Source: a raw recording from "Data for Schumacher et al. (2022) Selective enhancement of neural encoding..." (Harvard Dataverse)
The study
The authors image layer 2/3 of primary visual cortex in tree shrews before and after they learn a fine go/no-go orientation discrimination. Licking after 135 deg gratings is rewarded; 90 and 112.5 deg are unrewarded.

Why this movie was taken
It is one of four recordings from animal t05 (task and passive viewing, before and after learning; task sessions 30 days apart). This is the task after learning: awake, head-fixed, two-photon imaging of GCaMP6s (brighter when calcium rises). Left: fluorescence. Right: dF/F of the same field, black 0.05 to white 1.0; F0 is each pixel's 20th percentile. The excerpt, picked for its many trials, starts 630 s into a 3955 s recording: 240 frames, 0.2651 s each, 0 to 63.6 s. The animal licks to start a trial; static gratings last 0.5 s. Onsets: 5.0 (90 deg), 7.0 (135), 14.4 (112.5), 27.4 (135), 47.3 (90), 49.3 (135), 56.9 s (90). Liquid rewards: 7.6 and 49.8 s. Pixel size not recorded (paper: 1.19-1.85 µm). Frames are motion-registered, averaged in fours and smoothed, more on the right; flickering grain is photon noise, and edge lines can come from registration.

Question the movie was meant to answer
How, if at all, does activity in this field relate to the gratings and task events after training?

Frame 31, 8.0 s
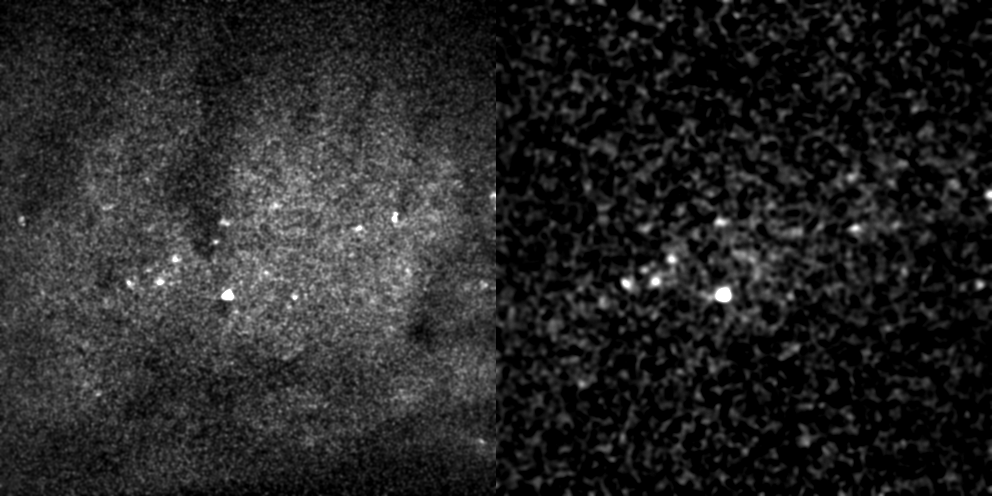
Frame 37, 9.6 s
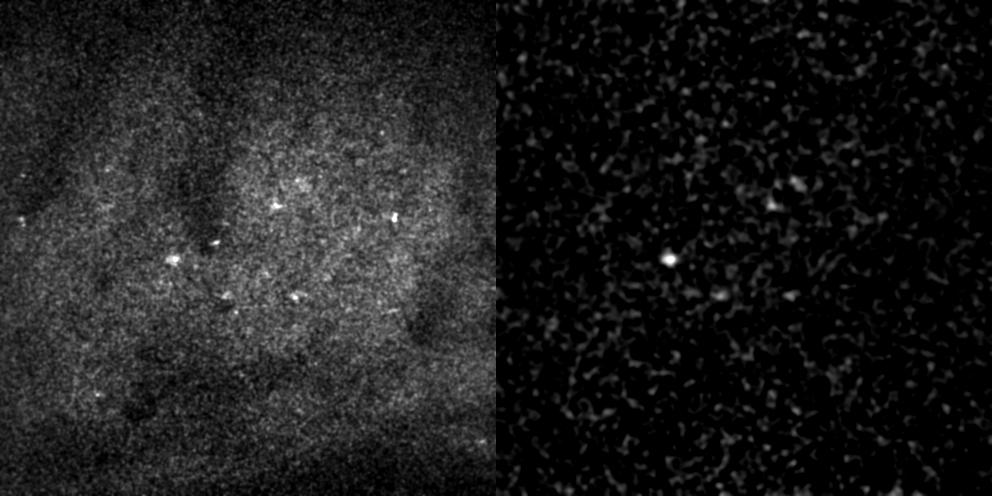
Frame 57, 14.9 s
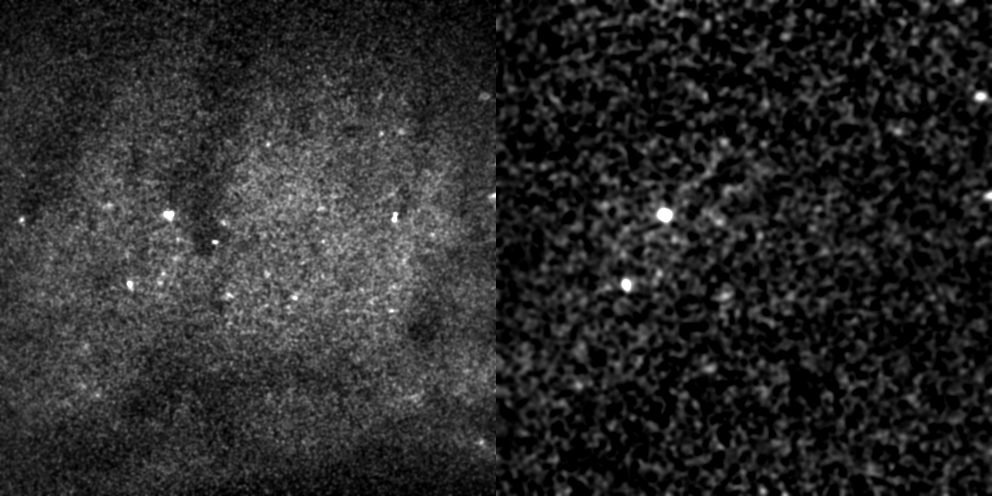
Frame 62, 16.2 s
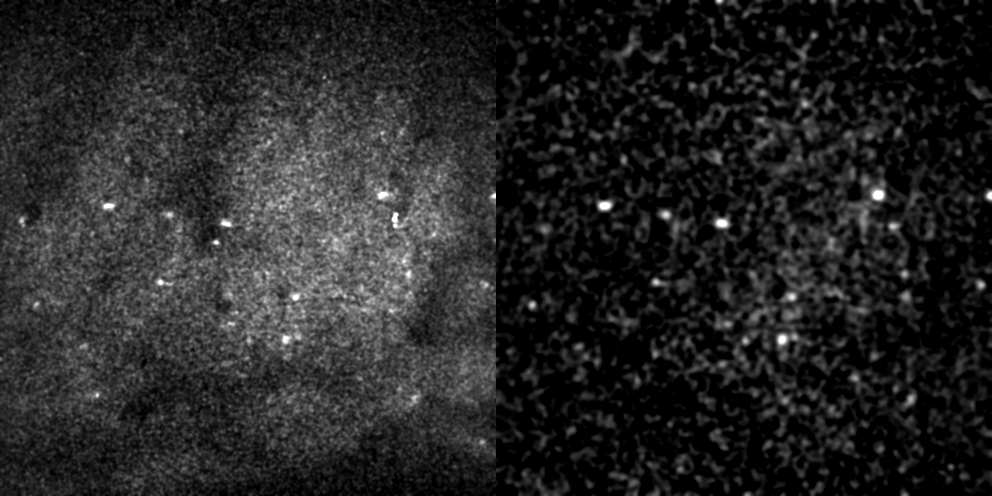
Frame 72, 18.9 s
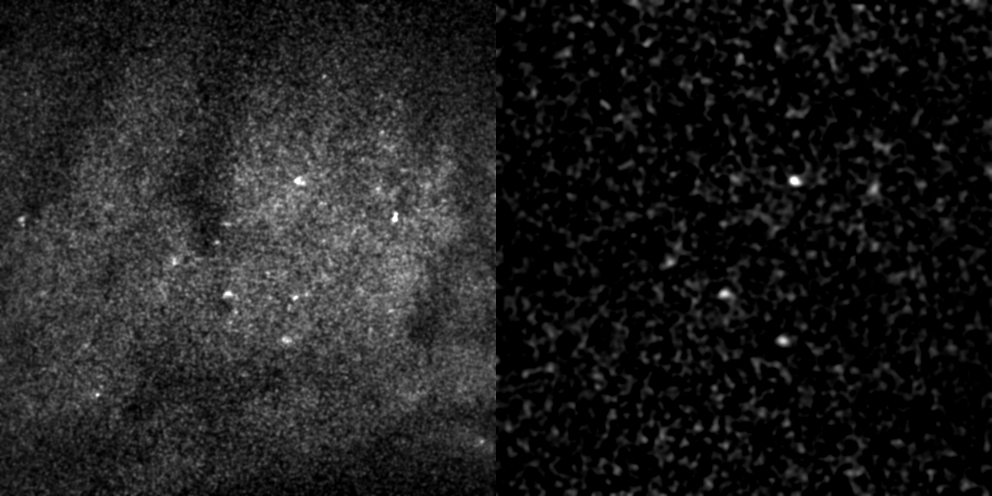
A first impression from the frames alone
A 'late' neuron that follows 135 and 112.5 deg gratings by one to several seconds and is never among the first responders. Seen in frames: one compact cell sits at the same place at 8.0-10.6 s, 20.0 s, 28.7-30.9 s and 52.7 s. It is lit 1.0 s or more after all three 135 deg onsets, and again 5.6 s after 112.5 deg. It is absent at 7.2, 14.9, 27.7 and 49.8 s, and not evident after the last 90 deg grating (57.5-60.1 s). The notes describe these events separately and do not link them. Its firing comes in bouts (a dip and rebound near 30 s), occurs with and without reward, and far outlasts 0.5 s of visual drive. Inference: a delayed, recurrently driven cell tied to target-like stimuli. It could carry stimulus memory, a feedback signal or a post-lick state. Chance reactivation of a very active cell is the main alternative.

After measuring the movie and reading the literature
A long-firing neuron, but not purely 'late'
One brain cell fired for seconds after all four non-90-degree stripe patterns in a trained animal, but in three of those four trials it had already started within three quarters of a second, and a month earlier it answered the middle orientation at once, so it is not a cell that only responds late.

The first reader proposed a neuron that answers target-like gratings only after one to several seconds. The tests that would decide its meaning, namely alignment to licks and eye movements, the full session, and passive viewing, could not be run. What follows rests on one cell, seven trials after training and seven before.

The cell is real. A compact spot at y258, x174 returns within one pixel and exceeds 5 SD of local contrast in 22% of frames. Late activity follows 4 of 4 non-90 gratings and 0 of 3 90 deg gratings, although two of the 90 deg windows last only two seconds. This firing is not scattered: 43 of 100 frames lie above threshold 1-6 s after a grating, against 3 of 93 later. That count speaks against simple chance reactivation.

The 'late' label fails when every frame is read. In 3 of 4 non-90 trials the cell exceeds 5 SD within 0.75 s: both the 7.0 s and 27.4 s 135 deg trials, and the 112.5 deg trial, where it reaches dF/F 0.89 at 0.71 s. The sampled stills fell on either side of that peak. Only the 49.3 s trial is clearly late, by 3.2 s. It also fired once, at 40.3 s, 12.9 s after any grating. In fairness, its post-training onsets are 0.2 s behind the median responder in two trials.

Thirty days earlier the same cell, located to within a pixel from its neighbours, stepped up with the 112.5 deg grating in the same frame as two reference cells, reaching 20 SD. It was already slightly raised before onset, so it cannot be ranked first. Four 135 deg gratings gave no late bout. Over both movies, prompt responses number 2 of 2 at 112.5 deg, 2 of 7 at 135 deg and 0 of 5 at 90 deg.

I read it as an orientation-tuned cell, re-excited after non-90 gratings in the trained session by behaviour, state or eye movement. The prompt responses and long bouts are seen; tuning and cause are inferred. A learned persistent signal is not excluded, because 4 of 4 late after training contrasts with 0 of 4 at 135 deg before. The cell was chosen after the fact, and 3 of 68 regions follow the same rule, including the prompt 135 deg lead cell.

Early-then-late V1 activity after a brief grating is known in mice (PMC4537103), as is delayed persistent activity (PMC7973048). The source paper could not be opened. What remains new is one tree shrew cell in one excerpt.

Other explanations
1. Learned, target-linked persistent or delayed activity. For: 4/4 non-90 late against 0/3 for 90 deg after training; 0/4 135 deg before; with and without reward. Against: 3/4 start within 0.75 s, delay varies, one blank-period event, cell chosen after the fact, two 90 deg windows short, one excerpt per session and the pre excerpt is near that session's end. About 12%.
2. Untriggered ongoing bouts falling by chance after gratings. For: events at 40.3 s and 35.3 s without a recent grating; r = 0.52 with population mean away from gratings. Against: 43/100 versus 3/93 frames; circular shifts give the 4/4 and 0/3 pattern in 1.3%, though shifts are autocorrelated and uncorrected for choice of cell. About 20%.
3. Grating-offset response. For: the two 135 deg rises straddle the 0.5 s offset. Against: 3.2 s delay in one trial, bouts up to 5 s. About 5%.
4. Artefact of neighbour bleed, neuropil or motion. Against: compact, fixed within 1 px, >10 SD local contrast. About 3%.

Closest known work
Nearest, PMC4537103 (opened passages): awake mouse V1, a grating flash evokes an early response and an orientation-selective late reactivation starting hundreds of ms later and lasting about 2 s, in naive animals. Same: early then late V1 activity outlasting a brief grating. Differs: mouse, no evident late LFP activity for flashes over 200 ms; here gratings last 0.5 s and the delay varies.
PMC7973048 (opened passages): cue-evoked persistent activity in mouse V1, including a delayed transient peak, with and without reward. Differs: mouse, conditioning tasks, blinded classification.
PMC7237886 (opened passages): two-photon V1 layer 2/3 before, during and after a rewarded stimulus; no comparable single late cell in the passages read.
PMC6137817 (not opened, abstract): V1 cells responsive to expected reward location.
Left as new: at most one tree shrew cell in one excerpt.

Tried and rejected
Drift or neighbour bleed: rejected, peak fixed within 1 px. Population-wide event at each late bout: not seen at 40.3 or 52.5 s. Calling the cell special from the shift test: rejected, since 3 of 68 ROIs meet the same rule, including the prompt 135 deg lead cell; shifted data give 0.12 ROIs on average and at least one in 10.5% of shifts, so stimulus-following late activity is not unique to it. Pre dF/F 0.38 at 4.2 s: mostly diffuse, 3.1 SD. My reading that the late firing is merely irregular ongoing activity was weakened by the count by time since grating. Ranking the pre response first of 9: dropped, because the cell was already raised. First ROI list duplicated saturated peaks and was rebuilt.
Averaging and excerpting: averaging in fours plus smoothing blurs onsets to about 0.3 s and shows onsets up to one frame early in the reference cells; it cannot make a 3.2 s delay or multi-second bouts. Saturation at dF/F 1.0 hides peak size. The 64 s excerpt, chosen for many trials, could produce the 4/4 against 0/3 contrast by small numbers. The registered field cannot fully exclude slow focus change, but neighbours do not brighten with it.

